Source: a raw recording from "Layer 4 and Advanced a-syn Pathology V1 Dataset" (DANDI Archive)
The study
Alpha-synuclein preformed fibrils, which seed Lewy-like aggregates, were injected into mouse primary visual cortex (V1), and neuronal calcium was imaged there in vivo months later. The files do not say whether a given mouse received fibrils or was a control.

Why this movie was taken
It is one of many runs collected to follow V1 activity after injection; nobody chose it for what it shows. It is a visual stimulation run (labelled DG, read as drifting gratings) in a live Scnn1a-Cre:GCaMP8s mouse, 3 months after injection. Stimulus times are not stored. Two-photon imaging shows GCaMP8s, a calcium indicator mainly in layer 4 excitatory neurons; it brightens when they fire and does not label aggregates. Left: fluorescence, fixed contrast. Right: same field, dF/F against each pixel's 30th percentile in this clip, 0% (black) to +107% (white); fine speckle is noise, embossed edges are tissue motion. The clip covers 59.6 s (150 frames, about 0.4 s apart, each averaging 4 raw frames), an excerpt of a longer run, so brief events are blurred. Frames were rigidly aligned, smoothed and downsized; bleaching was not corrected. Scale and depth are not given; the view may be rotated or mirrored.

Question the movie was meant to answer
Which cells in this field change in calcium signal during the run, when, and are any changes shared between cells?

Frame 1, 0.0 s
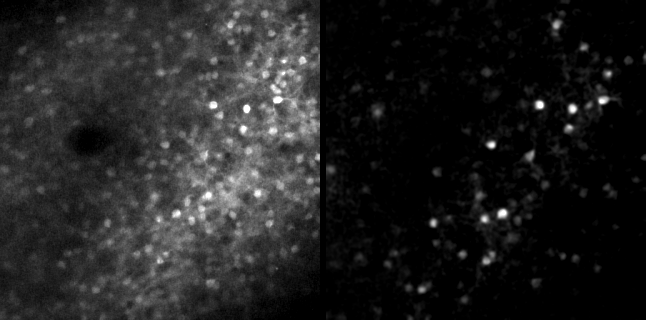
Layer 4 excitatory neurons are the main receivers of visual thalamic input in V1, and here their spiking is read through GCaMP8s: action potentials open voltage-gated calcium channels, calcium binds the indicator, and it brightens, then fades as calcium is cleared. In other recordings from mouse V1, each grating direction drives only the subset of cells tuned to it. The run asks which cells respond, when, and which respond together, three months after injection; whether this mouse received fibrils is unknown.

The labelled somata crowd into a diagonal band, with haze between them from dendrites, axons and out-of-focus cells. The sparser side may lie at another depth in a tilted plane or express less indicator, and the dark oval there is probably a blood vessel, which holds no indicator and shadows tissue below.

The network is already sparsely active as the excerpt opens. About seven somata stand far above their own baselines, scattered among many quiet or weakly raised neighbours, so calcium is high in selected cells rather than across the population. One active cell also shows raised signal in short processes, probably proximal dendrites. A stimulus could be driving this, but spontaneous firing fits equally well.

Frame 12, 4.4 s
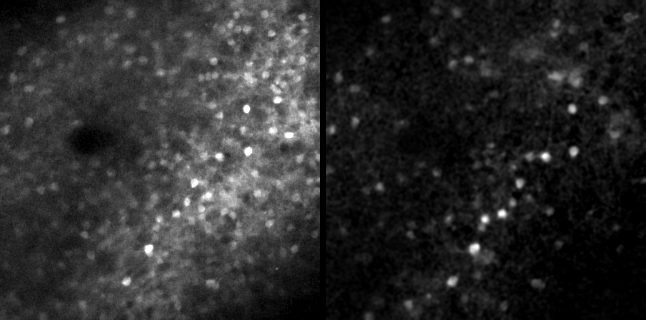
Activity passes from one sparse set of layer 4 neurons to a partly different one, with a field-wide dip between them. Calcium first falls in most of the cells active at the start, and two of them fade almost to baseline over about 4 s. GCaMP8s usually decays within about a second after a short burst, so this slower fall probably reflects firing that tapers off.

Recruitment begins at 1.6-2.0 s: the closely spaced pair lower in the band brightens again, and a triangular soma that had dimmed flares and then fades. Its neighbour peaks later, and further somata along the band join between 2.8 and 4.4 s. One cell in the upper band stays raised throughout.

The haze between somata sinks by about a tenth to 1.2 s and rebounds from 1.6 s, when the first somata come on. The same somata stay in view and equally distinct, so shared activity in dendrites and axons explains it better than focus drift. The first onsets are therefore partly shared and the later ones staggered; a new grating recruiting differently tuned cells is possible, but so is spontaneous turnover.

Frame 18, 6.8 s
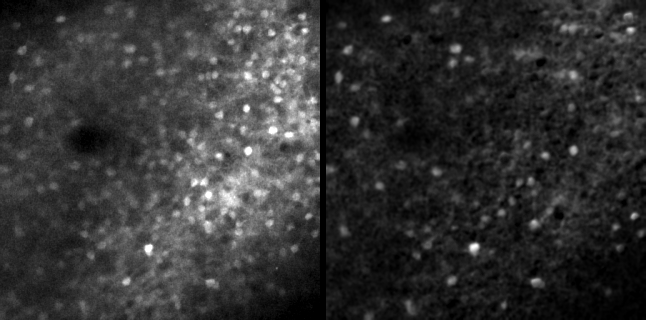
The string of layer 4 neurons recruited along the band winds down while activity moves to scattered cells elsewhere. Calcium falls in most of that string from 4.4 to 6.8 s. The closely spaced pair drops steeply by 5.6 s and a cell higher up declines more slowly, so firing probably ends at different times rather than being cut off at once. A bright soma just below the string, possibly two touching cells, dips at 5.2-5.6 s and then recovers fully by 6.8 s, which suggests renewed firing. One soma in the upper band stays raised.

Replacements come one by one. A soma on the sparse side flares at 5.2-5.6 s, another at the band's far upper end peaks at 5.6-6.0 s, and both then fade. Within the string, a soma beside an already active one rises to about 6.0 s. At 6.4-6.8 s a further cell brightens with a faint streak beside it, possibly a dendrite. Tissue motion embosses the band by then, so weaker changes there are unreliable.

The haze climbs to a peak at 6.0-6.4 s while the string fades, so dendritic and axonal activity need not follow the brightest somata. The string's decline could follow a stimulus ending or changing, or ordinary spontaneous turnover.

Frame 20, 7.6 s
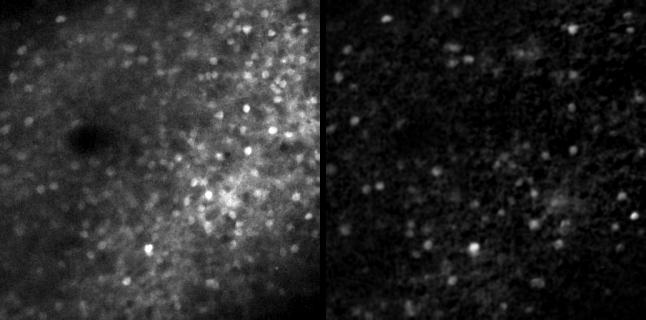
The layer 4 population quiets in its shared signal while a few cells start firing on their own. GCaMP8s signal between somata falls across much of the band, mostly within the first 0.4 s, which probably reflects less activity in dendrites, axons and out-of-focus cells. The tissue motion seen at 6.8 s also eases, so a focus change could account for part of the drop.

Against that decline, a soma in the upper band rises sharply by 7.2 s and stays high, and two near the band's outer edge also brighten. Because these cells rise while their surroundings dim, local firing explains them better than a field-wide shift. The bright soma below the former string remains raised, whereas several previously active cells lose calcium, including a bright soma mid-band and another low in the field.

The streak noted earlier as a possible dendrite fades along with the dark patch beside it, so displacement is now a stronger explanation. Shared dimming could follow a stimulus change or a spontaneous drop in network drive.

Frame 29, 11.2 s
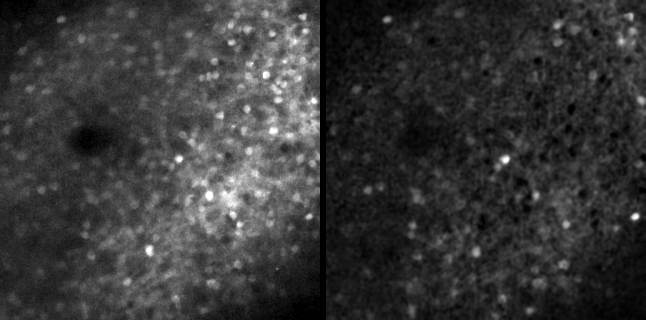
The layer 4 population reaches a low, then a new small group of neurons takes over. Shared signal between somata keeps falling to 8.4 s and stays low in the lower field at 8.8 s. Over the same period, the bright soma below the former string, several sparse-side somata and the upper-band soma that rose by 7.2 s all lose calcium, so their firing probably tapers off. The cell at the band's outer edge stays high.

Recruitment is again staggered. A soma at the far side of the band brightens by 8.8 s with a thin process, probably a dendrite. A cell on the band's inner edge climbs from 9.6 s to a strong peak at 11.2 s, suggesting sustained or growing firing, with a weaker rise in its neighbour. An upper-band soma peaks near 10.4 s.

By 11.2 s the haze rises widely while many somata sink to baseline or below. Dendritic and axonal activity could contribute, but that opposite change also fits a focus shift.

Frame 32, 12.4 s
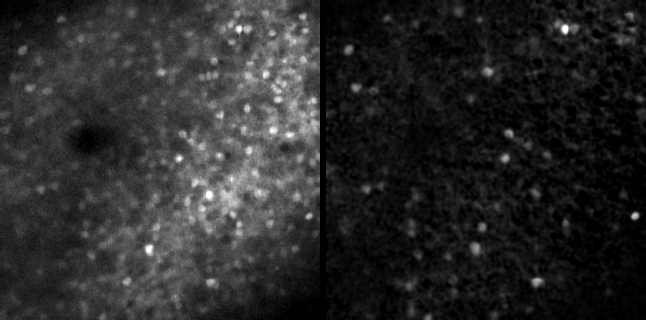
Several widely separated layer 4 neurons now switch on almost together, unlike the mostly staggered recruitment before. Between 11.6 and 12.0 s, GCaMP8s rises sharply in an upper-band soma and in a sparse-side soma, with weaker rises in a neighbour of the latter and a cell between the two regions. Similar timing across such distances suggests common drive, perhaps a new grating, though a spontaneous network event could do the same. A lower-field soma starts earlier, by 11.6 s, and another at the band's inner edge climbs through 12.4 s.

The inner-edge cell that peaked at 11.2 s declines gradually and its neighbour fades sooner, so their firing probably tapers off. The outer-edge cell stays high.

The haze lasts through 11.6 s, then collapses by 12.4 s. Dendritic and axonal activity may have fallen, but a focus shift remains plausible. The sparse-side soma's slight dimming after 12.0 s fits calcium clearance after a brief burst.

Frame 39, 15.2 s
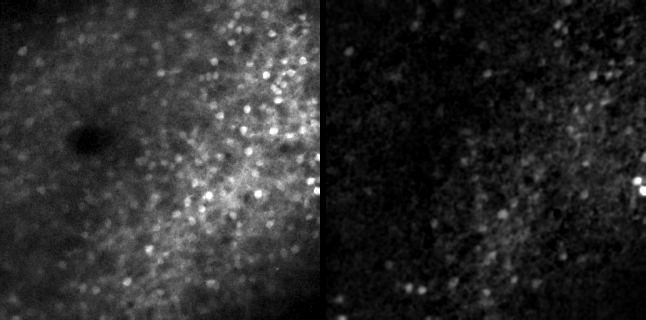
The group of layer 4 neurons that switched on together now shuts off at mixed rates, and two neighbours then fire abruptly. GCaMP8s drops within 0.4 s in one of the two inner-edge cells and more slowly in the other. The upper-band soma falls mainly between 12.8 and 13.2 s, and the outer-edge cell, long active, fades by 14.4 s. Brief bursts in some cells and tapering firing in others would give this spread, so any common drive probably set their onset more than their duration.

Meanwhile one soma low in the field, already weakly raised, strengthens from about 13.2 s, and a close neighbour joins it by 14.4 s; both stay raised. At 15.2 s two adjacent somata at the field's margin jump from near baseline to among the brightest, within one interval. Nearby cells do not jump with them, which favours strong, near-synchronous local firing, perhaps through shared input.

Haze builds along the band from 13.2 s while the sparse side darkens, so shared dendritic and axonal activity or a focal tilt could explain it.

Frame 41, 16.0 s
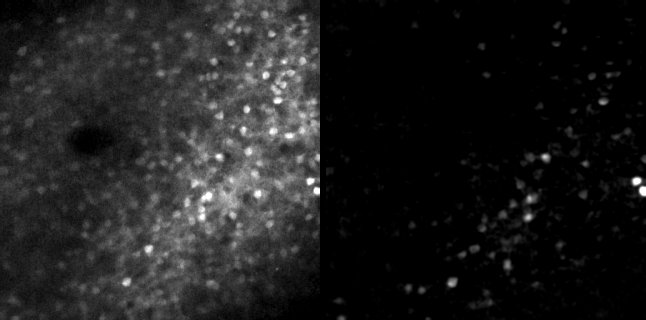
A second group of layer 4 neurons joins the margin pair within about 0.4 s, so the pair's jump now looks like the leading edge of a wider recruitment rather than a purely local event. At 15.6 s, GCaMP8s rises together in two close somata in the middle of the band, two others nearer its inner edge, one in the upper band and one low in the field. Most hold or strengthen at 16.0 s, and the margin pair stays at the top of the display range, which suggests continued firing. Shared drive, perhaps a new grating reaching similarly tuned cells, fits this timing, but a spontaneous network event does too.

By 16.0 s the signal between somata falls by about an eighth across the whole field, including the sparse side, while the recruited cells stay bright. The quiet somata lose only about half as much contrast and remain equally distinct, which fits a widespread drop in dendritic and axonal calcium better than a simple change of brightness or focus. Because soma readings include this haze, modest dimming in other cells, such as the low pair active since 13.2 s, is not clear evidence that their firing stopped.

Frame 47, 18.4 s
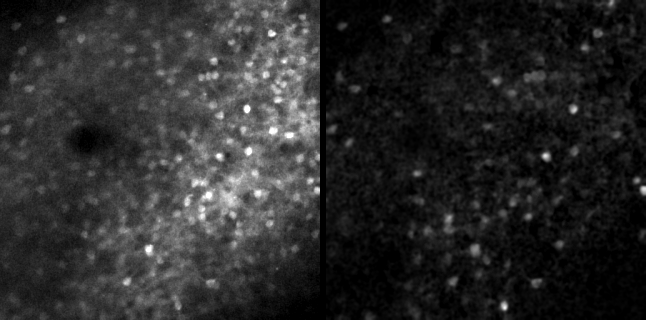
The second recruited group of layer 4 neurons winds down into a field-wide low, and a different, more dispersed set then switches on. By 16.8-17.2 s GCaMP8s remains clearly raised in only a few cells: the margin pair, one mid-band soma and two low in the field. The haze bottoms out at the same time, about a fifth below its level at 15.6 s, so the lull probably involves dendrites and axons as well as cell bodies. The pair also diverges: one cell fades steadily while its neighbour stays bright, so their joint onset probably did not set a common firing duration. The mid-band soma holds throughout, which suggests sustained firing.

From 17.6 s an upper-band soma and another at the bottom of the field start together and strengthen, joined by several sparse-side cells. Haze rises everywhere with them, recovering most of its loss by 18.4 s, while somata stay in place and equally distinct. Displacement or refocusing therefore explains little of it. Somatic and shared dendritic and axonal activity seem to return together, driven by a grating, a spontaneous event or a change in arousal.

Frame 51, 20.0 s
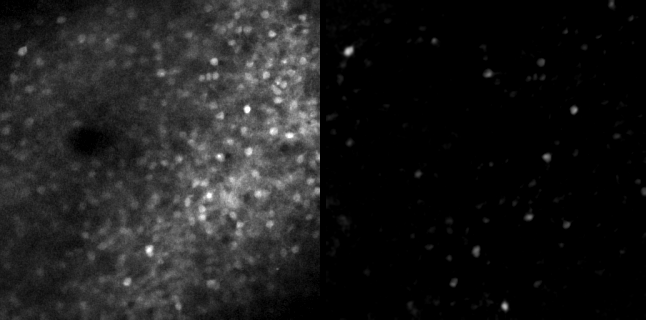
The dispersed layer 4 group loses most of its weaker members, while one sparse-side neuron begins firing strongly as the others fade. That soma brightens by 19.2 s, peaks near 19.6 s and stays high at 20.0 s, so its rise against dimming surroundings points to local firing. Several of its sparse-side neighbours fade, as does the last bright margin cell, and a close pair in the lower band rises briefly at 18.8 s before declining. The upper-band soma stays raised, while the mid-band and bottom-field cells dim only modestly, which fits sustained firing that eases.

The haze declines after 18.8 s, then falls abruptly across the field at 20.0 s. Drops also began near 7.2, 12.0 and 16.0 s, with a shallow one at 3.2 s, so they come about every 4 s. That regularity makes random focus drift unlikely. In the large drop after 15.6 s, the loss was far smaller in the vessel shadow than in labelled tissue, which argues against stray screen light added evenly over the field. A stimulus cycle acting through shared dendritic and axonal activity is the better explanation, though it cannot be confirmed without stimulus times.

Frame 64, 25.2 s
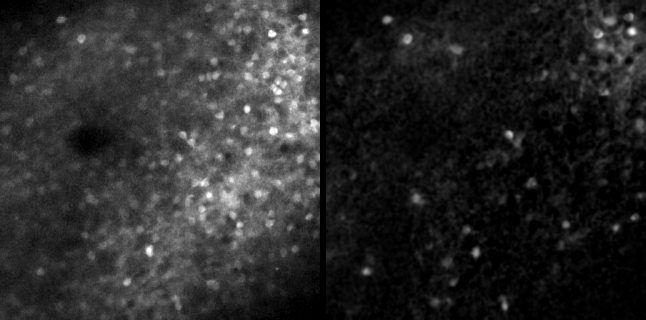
The layer 4 population sinks into its deepest lull so far, then a new, spatially patterned set of neurons switches on. By 20.8 s GCaMP8s stays visibly raised in only about ten somata, most of them weakly. The strong sparse-side cell has lost most of its signal, so its firing was probably brief, and it rises again more weakly near 23.6 s. One lower-band soma stays raised throughout, while an upper-band soma strengthens to a peak near 24.0 s and then fades.

Between 24.4 and 25.2 s calcium jumps in two upper sparse-side somata, an inner-edge cell with an adjoining process or neighbour, a soma low on the sparse side, and a cluster at the band's far upper end. In that cluster the tissue between somata brightens while many cell bodies stay dark, suggesting local dendritic and axonal activity with selective firing; a tilted focus shift could contribute. Shared input, visual or spontaneous, fits the timing.

The haze recovers only partly from its low at 20.8 s, dips again by about 7% to 24.0 s and then rebounds as this group switches on. The dip is shallow, because little signal was left to lose, but it keeps the roughly 4 s rhythm.

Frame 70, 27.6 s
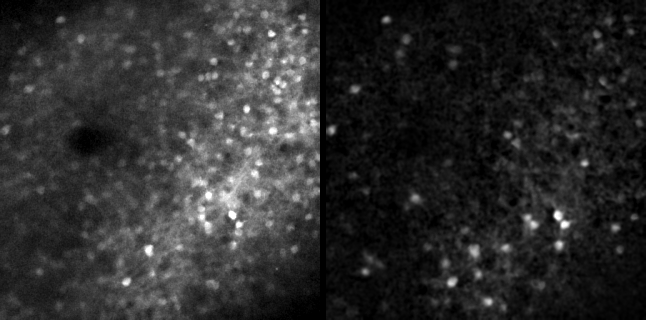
Layer 4 activity shifts from the patchwork recruited by 25.2 s to a compact group in the lower band, which builds slowly and then surges. The glow between somata at the band's far upper end weakens at 25.6 s, returns at 26.0 s and is largely gone by 26.4 s, while its cell bodies fade over about 2 s. The inner-edge cell peaks at 26.0 s and then declines. The structure beside it holds its signal longer, so it is more likely a separate neuron than a process.

In the lower band, one soma was already raised, and an adjacent pair comes on in turn between 26.0 and 27.2 s. At 27.6 s a weakly active neighbour jumps to the top of the display range, while several nearby somata and one toward the outer edge also brighten. Fine streaks and haze appear around this group, probably from active dendrites and axons. Shared local input, with recurrent excitation possibly adding to it, would fit a gradual build-up followed by a near-synchronous surge. A new grating could trigger that last step, but a spontaneous event remains possible.

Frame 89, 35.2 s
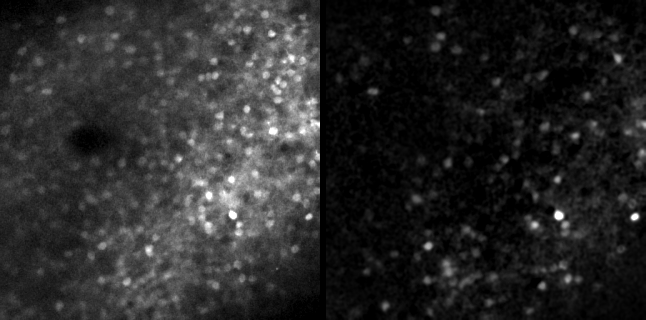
The layer 4 surge breaks up into a few persistently active neurons while new groups come and go around them. The lower-band soma that jumped at 27.6 s stays at the top of the display range through 35.2 s, far outlasting GCaMP8s decay, so it probably keeps firing. Its neighbour fades between 30.0 and 32.8 s. A distant outer-edge soma switches on by 28.8 s and also persists.

At 28.8 s the low-field group, an inner-edge cell and the far upper cluster are active together. The upper cluster fades by 30.0 s and the low-field group by 31.2 s, whereas another inner-edge soma peaks near 30.0 s and declines slowly. Shared input could start such groups without setting how long each cell fires.

A string of inner-edge somata is raised at 32.8 s, then two mid-band somata brighten by 34.0 s. Another soma strengthens then with a thin streak, probably a dendrite, and both fade by 35.2 s. Visual drive and spontaneous turnover both remain possible.

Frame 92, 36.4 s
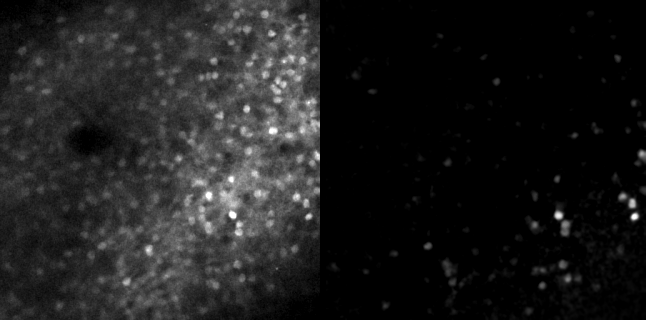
A small cluster of layer 4 neurons at the band's outer edge starts firing together beside a cell that was already active. By 35.6 s, GCaMP8s rises in two adjacent somata next to the persistent outer-edge cell and in another farther along the margin. The cell nearest the persistent one strengthens through 36.0 s, and all three remain clearly raised at 36.4 s. Shared local input, or recurrent excitation from the active neighbour, could recruit them, but a new grating or a spontaneous event fits too. The lower-band soma active since 27.6 s keeps its calcium high, and the pair beside it also stays raised, so probably both keep firing.

Between 36.0 and 36.4 s the haze falls by about a tenth across the whole field, including the sparse side. Quiet somata keep more of their contrast than the haze does and remain equally distinct, so a drop in shared dendritic and axonal calcium fits better than a simple brightness or focus change. Modest dimming of somata is still weak evidence that firing stopped, because the haze lies over them. The timing again fits the 4 s rhythm, after lows near 24.0 and 31.6 s and a shallow one near 29 s.

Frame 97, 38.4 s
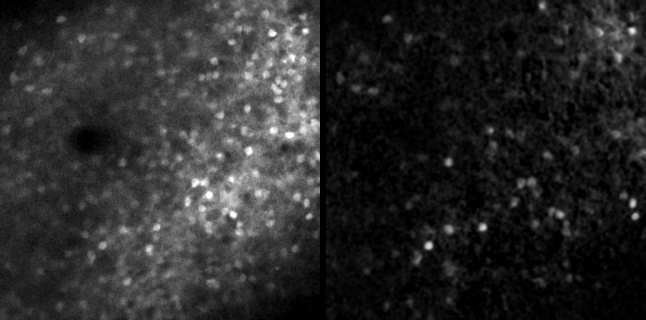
Layer 4 activity moves from the outer-edge cluster to a line of neurons along the band's inner edge, and then to its far upper end. The outer-edge pair stays bright through 37.6 s before easing. The lower-band soma active since 27.6 s also loses calcium gradually, so its long firing is probably tapering off.

Recruitment is staggered. By 37.6 s GCaMP8s is raised in a sparse-side soma and an inner-edge soma. A second inner-edge cell climbs at 38.0 s and is among the brightest at 38.4 s, when a third lights between them. A small mid-band cluster also comes on. Similarly tuned cells responding to one stimulus could share this timing loosely, but spontaneous spread fits too.

The haze that fell at 36.4 s returns everywhere by 37.2 s, rising about 13% while the contrast of quiet somata does not change. That points to calcium returning in dendrites and axons rather than a brightness or focus change. The later rise at the far upper end is local: several somata and the tissue between them brighten while neighbouring cell bodies stay dark, as near 25 s. Dendritic and axonal activity there is likely, although tilted refocusing could contribute.

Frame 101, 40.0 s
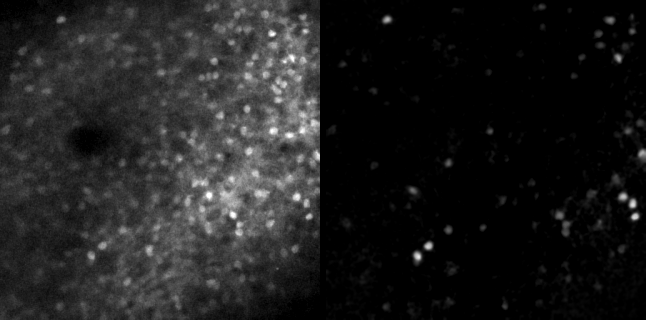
Activity now concentrates in a few layer 4 neurons at two separate sites while the looser recruitment fades. By 38.8 s GCaMP8s jumps in a soma touching the bright inner-edge cell, and both stay high through 40.0 s. Their staggered onset fits shared input or spread between neighbours. An outer-margin soma strengthens by 39.2 s, and another beside the outer-edge pair climbs through 40.0 s. The pair remains bright, so its earlier easing did not end its activity. An upper sparse-side soma peaks around 39.2-39.6 s, well apart from these groups.

The other inner-edge cells and the mid-band cluster lose calcium, so their firing probably tapers off. At the far upper end the tissue glow fades, leaving several active somata.

Haze falls by 39.2 s and drops field-wide at 40.0 s, 3.6 s after the previous drop began. This continues the roughly 4 s rhythm and fits shared dendritic and axonal activity following a stimulus cycle, without establishing it. A sparse-side soma appears during the drop, which favours real firing there.

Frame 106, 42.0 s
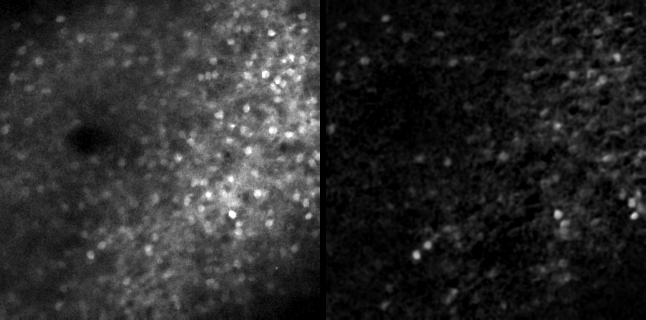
The two active layer 4 sites outlast the rest, but their firing probably eases while other neurons begin to replace them. GCaMP8s falls in both inner-edge cells by 40.4 s, yet they stay well above baseline. At the outer margin the innermost of three clustered somata fades by 41.6 s, while the other two remain raised. The upper sparse-side soma declines gradually, as do two other sparse-side cells.

New activity builds from 41.2 s in a few upper-band somata. A mid-band cell emerges by 41.6 s and strengthens by 42.0 s. The lower-band soma that fired for so long after 27.6 s, and had tapered to a weak signal by 40.4 s, climbs again to 42.0 s and stands out from its surroundings, so it probably resumes stronger firing.

Haze reaches its low at 40.4 s, then recovers over about 1.6 s. A fall over 0.8 s is fast enough to accommodate with GCaMP8s clearance, and a slower recovery fits gradually returning dendritic and axonal activity. Motion embosses the band by 42.0 s, with soma-sized dark spots in the haze, so its weaker changes are unreliable.

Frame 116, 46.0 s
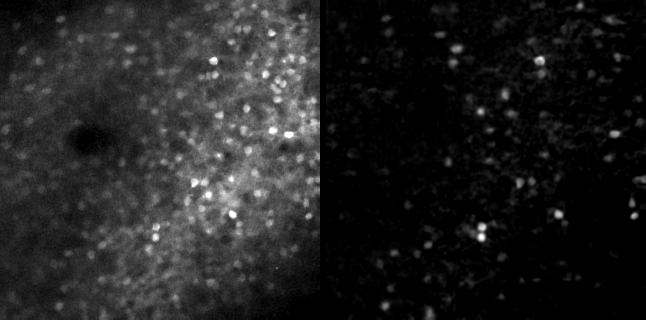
Layer 4 activity shifts from isolated strong responders to a dispersed group with partly shared onset. An upper-band soma jumps by 42.8 s and fades within about 2 s, which suggests a brief burst. The lower-band soma that brightened at 42.0 s strengthens to 44.0-44.8 s, while its neighbour peaks early and fades. Adjacent cells therefore again differ in firing duration. A low-field soma peaks alone near 44.0 s.

By 44.8 s GCaMP8s rises in two upper sparse-side somata, several toward the band's inner edge and two at its far upper end. Most stay raised while the haze dims, which favours real firing and perhaps common drive. A lower inner-edge soma climbs to 45.2 s beside a curved streak, possibly a dendrite. Its touching neighbour, one upper-band soma and one outer-band soma then jump by 46.0 s.

Haze falls by 44.8 s, near the suggested 4 s spacing, but it partly recovers and collapses again by 46.0 s, which weakens a simple cycle.

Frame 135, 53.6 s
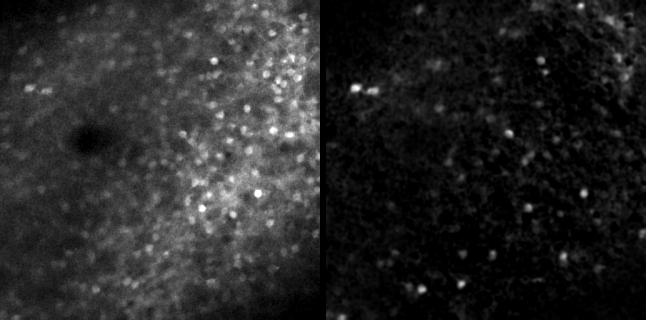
The layer 4 population falls into a brief lull, then recruits a new group in which a few neurons keep firing. At 47.2 s GCaMP8s is still high in the touching inner-edge pair, the upper-band soma and a newly active mid-band cell, but nearly all have dimmed by 48.4 s.

By 49.6 s two touching mid-band somata and several cells around them are raised, with local haze that probably includes active dendrites and axons. One of the two then strengthens while its partner fades, so shared recruitment again does not fix duration. By 50.4 s an outer-band soma reaches the top of the display range. It stays there through a field-wide haze drop at 52.0-52.4 s, suggesting sustained firing, and eases by 53.6 s. As the haze rebounds, two adjacent sparse-side somata, quiet at 52.4 s, appear together with an inner-edge soma and others at the far upper end, consistent with shared input.

Haze lows at 48.4 and 52.4 s keep the 4 s rhythm, though the 46.0 s drop remains off-beat. The 52.4 s loss is far smaller in the vessel than in labelled tissue, so evenly added screen light is unlikely and a stimulus-linked signal in dendrites and axons is favoured.

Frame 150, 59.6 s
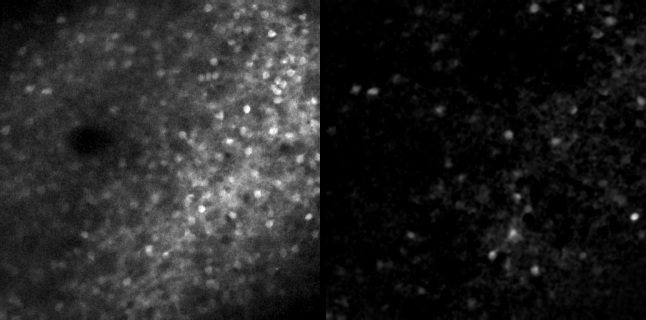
Layer 4 activity contracts to a few persistent neurons, then restarts at the outer margin and low in the band. Several mid-band somata rise weakly by 54.4 s, then mostly fade. The sparse-side pair stays bright, but one member loses most of its GCaMP8s signal by 56.8 s and brightens again at 58.0 s while its partner fades less, so shared onset again leaves firing duration to each cell.

One outer-margin soma, raised by 55.6 s, remains visible through a field-wide haze drop at 56.4-56.8 s and strengthens to 58.0-58.4 s, which suggests sustained firing. A second margin soma is bright by 57.6 s with a thin process, probably a dendrite, and has faded by 59.6 s. A lower-band soma then lights within a local halo, possibly active dendrites and axons, though motion could contribute.

The low at 56.8 s, after those at 48.4 and 52.4 s, strengthens the roughly 4 s rhythm. Quiet somata again lose less contrast than the haze and stay equally distinct, so shared dendritic and axonal activity is the best explanation. A brightness contribution is not excluded, and a stimulus cause still needs stimulus times.

